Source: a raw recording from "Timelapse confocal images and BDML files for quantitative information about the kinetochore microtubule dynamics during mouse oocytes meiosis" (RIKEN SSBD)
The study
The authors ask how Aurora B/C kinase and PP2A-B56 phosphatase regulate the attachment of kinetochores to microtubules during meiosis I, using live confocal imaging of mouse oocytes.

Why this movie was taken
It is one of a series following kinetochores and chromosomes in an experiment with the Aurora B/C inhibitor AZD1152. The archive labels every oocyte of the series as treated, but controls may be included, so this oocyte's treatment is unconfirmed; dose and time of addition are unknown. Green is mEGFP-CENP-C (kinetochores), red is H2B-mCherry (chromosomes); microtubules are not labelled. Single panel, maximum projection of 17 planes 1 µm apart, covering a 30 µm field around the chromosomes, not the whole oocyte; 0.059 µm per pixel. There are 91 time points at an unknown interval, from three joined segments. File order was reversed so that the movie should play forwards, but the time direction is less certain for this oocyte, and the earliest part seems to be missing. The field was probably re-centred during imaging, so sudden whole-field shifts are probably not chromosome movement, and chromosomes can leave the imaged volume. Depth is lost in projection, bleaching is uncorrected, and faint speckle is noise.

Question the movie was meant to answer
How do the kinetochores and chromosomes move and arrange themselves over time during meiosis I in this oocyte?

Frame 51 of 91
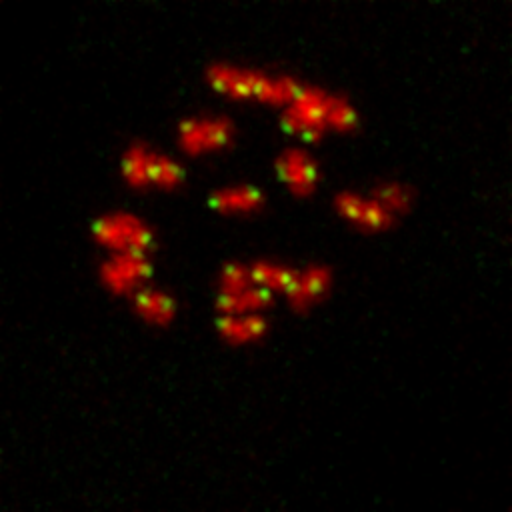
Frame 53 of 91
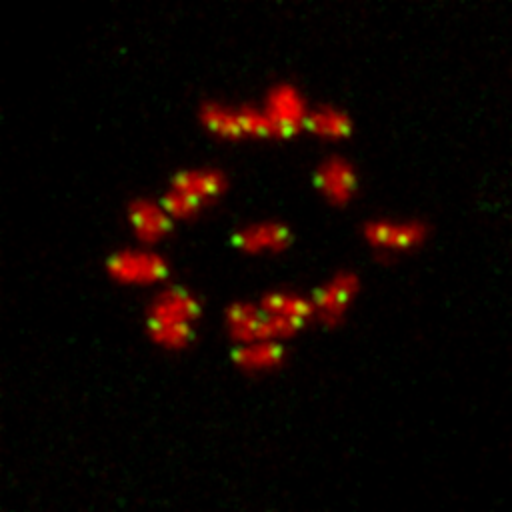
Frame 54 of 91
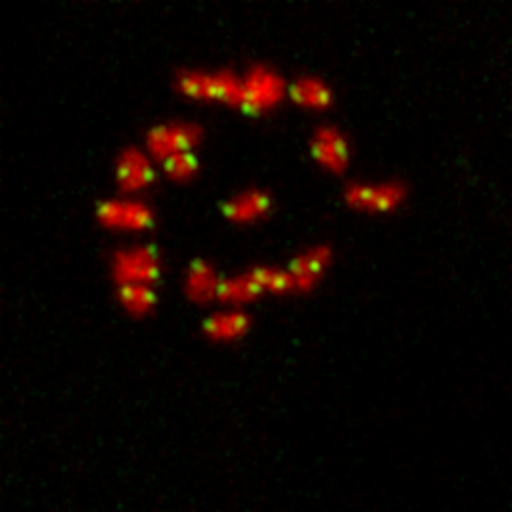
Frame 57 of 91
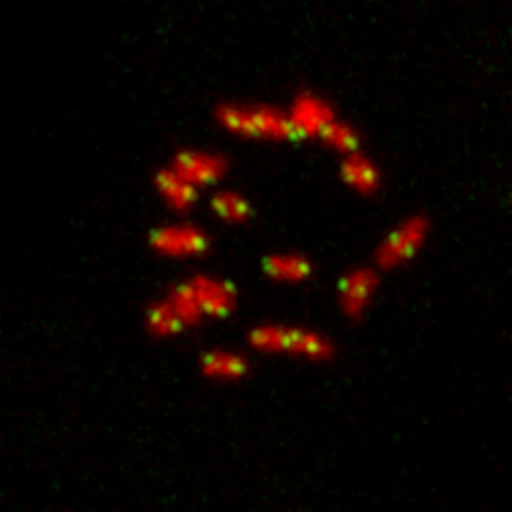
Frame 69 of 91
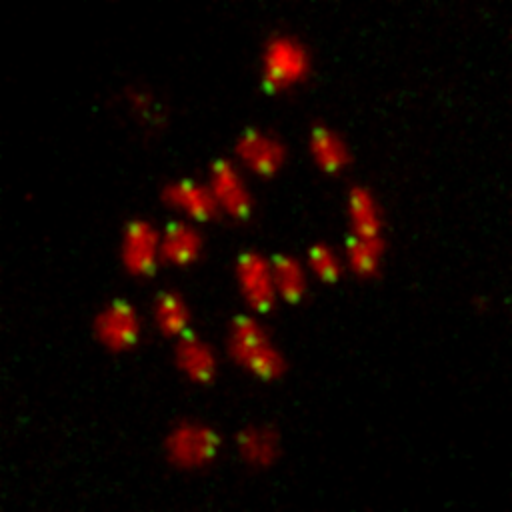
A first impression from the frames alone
A polar bivalent may have crossed from one spindle half to the other without bi-orienting. Seen: before frame 50 two outliers lie on one side of the band (lower left, then left) and one on the other. CENP-C pairs then turn clockwise continuously, so their left ends become upper-left ends by about frames 62-69. An outlier anchored to the left pole should therefore reappear at the upper left. Instead, the bivalent with both CENP-C signals on one side passes the ring and emerges at the opposite, lower end. By frame 69 the polar count has changed from two-plus-one to one-plus-two. A simple reading is that one left outlier stayed at its pole (the faint upper-left one), one crossed, and the original top outlier is the dim partner at the bottom. This revises the identities in note 18 and its statement that these bivalents were polar throughout. Inference: the bivalent may have exchanged poles, or been carried along microtubules past the equator without capture from both sides. Crowding at frames 54-65 makes identity uncertain, and 3D tilt could mislead.

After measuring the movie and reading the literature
A chromosome pair switches spindle sides without aligning
In one mouse egg cell preparing to divide, one paired chromosome left near one end of the spindle drifted to the middle, with both attachment points on the same face whenever they could be seen, and came out on the other end's side while the spindle was turning.

First, what could not be tested: only a maximum projection exists and poles are unlabelled, so the decisive test, a 3D signed axial track, was not possible, and attachment and force are inferred throughout.

Within that limit the observation holds for one of the three bivalents that were polar at the start. A and B lie far left of the band, C right. I fitted the spindle axis in each frame from the vector shared by bi-oriented CENP-C pairs; it turns through about 120 degrees between frames 44 and 70 and tilts strongly at 57-61, without going end-on. Along that axis A goes from +13.1 um to +0.9 at frame 60, -3.1 at 65 and -9.7 at 70, while B stays positive and C negative wherever seen. Projection therefore blurs when A crossed, but is unlikely to have produced the change of side.

A cannot be separated in frame 66. Counting 16 band members plus A, B, C and D gives the 20 mouse bivalents, so the bodies below the band at 68-70 should be A and C; the count is by eye and some members are clustered. D left the band for the upper side at 61-62, so the final count is two-plus-two.

Whenever resolved, both CENP-C signals of A sit on one face. At 63, 64 and 66 they are dim or hidden, so brief bi-orientation is not excluded.

In image coordinates A comes in from lower left and goes out at the bottom, its bearing ranging 201-255 degrees while the left pole swings from 228 to 108; B and C go with the axis. The turn may thus have passed a weakly held A by. Against this as the full cause: A's approach was mostly over by frame 56, and ring members also keep their image positions, which weakens the bearing test while A is near the ring.

In one of three other oocytes (L4), three bivalents make four side changes with little axis turning, each with a frame merged in the plate. None was seen in sampled frames of L1 or L8, which were not tracked. Treatment is unknown for all four.

The nearest opened paper describes achiasmate chromosomes crossing the midzone in live fly oocytes; univalents oscillate between poles in mouse oocytes. What is left as new is an apparently intact mouse bivalent doing so, in one oocyte during spindle turning. The source paper could not be read. I class it as a new case of a known kind.

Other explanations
1) Wrong identity. Against: 20-bivalent count, round shape and one-sided CENP-C before and after. For: frame 66 gap, a step of about 5 um in two frames, clustered band members. About 8%.
2) Tilt in projection. Against: B and C keep their signs; A lies beyond the projected band spread (about 5-6 um) on both sides, +13.1 and -9.7. For: strong tilt at 57-61 halves the pair length, no z data. About 7%.
3) Transient bi-orientation, then loss. Not excluded: A's CENP-C is dim at 63-64 and hidden at 66, perhaps at the edge of the volume. About 20%.
4) The spindle turned past a bivalent that did not turn with it. For: A's bearing. Against: early axial approach, L4 without turning; and constant bearing is weak evidence while A is near the ring (52-65), because ring members also keep their image positions by eye when a tilted ring precesses. The same applies to D. A contributor in perhaps 40%, compatible with the best explanation.
5) Extra pole. Microtubules unlabelled; pairs share one dominant axis. About 10%, overlapping.

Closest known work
Nearest: PMC2615114 (opened, passages; Hughes 2009, Drosophila oocytes): live achiasmate X chromosomes cross the spindle midzone, one five times in a nod mutant; homologs on one half-spindle have kinetochores oriented the same way. It cites Brunet et al. for mouse oocyte chromosomes oscillating about the midzone in prometaphase, possibly by lateral association. Same: crossing between half-spindles in live meiosis I. Differs: achiasmate homologs in fly.
PMC4507009 (opened, passages; Sakakibara 2015, mouse oocytes): univalents oscillate between spindle poles; spindle rotation is mentioned in a legend. Differs: univalents.
PMC12457643 (opened, passages; Kif11-haploinsufficient mouse oocytes): misaligned bivalents, merotely at the outer equator; no crossing in the passages read.
PMC5372006, PMC5832872 (abstracts only): congression without bi-orientation; lateral attachment.
Left as new: an apparently intact mouse bivalent, with one-sided CENP-C, ending on the other polar side, with the axis turning in one oocyte.

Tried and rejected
Nearest-neighbour axis fit: too noisy before frame 54, replaced by a common-vector fit. Phase correlation: not usable because bivalents move independently. Red area around the neighbour at frame 66: windows contain other bivalents, inconclusive. Fate of A after 70: A and C overlap at 71-72, so which one rejoins the band at about 75-76 cannot be said. L4 axial values use the centroid of the largest object, which changes as clumps merge; only large changes also seen by eye were kept. Earlier idea that D is a second non-co-rotating crosser: dropped, it starts at the equator and ring members also keep their bearing.

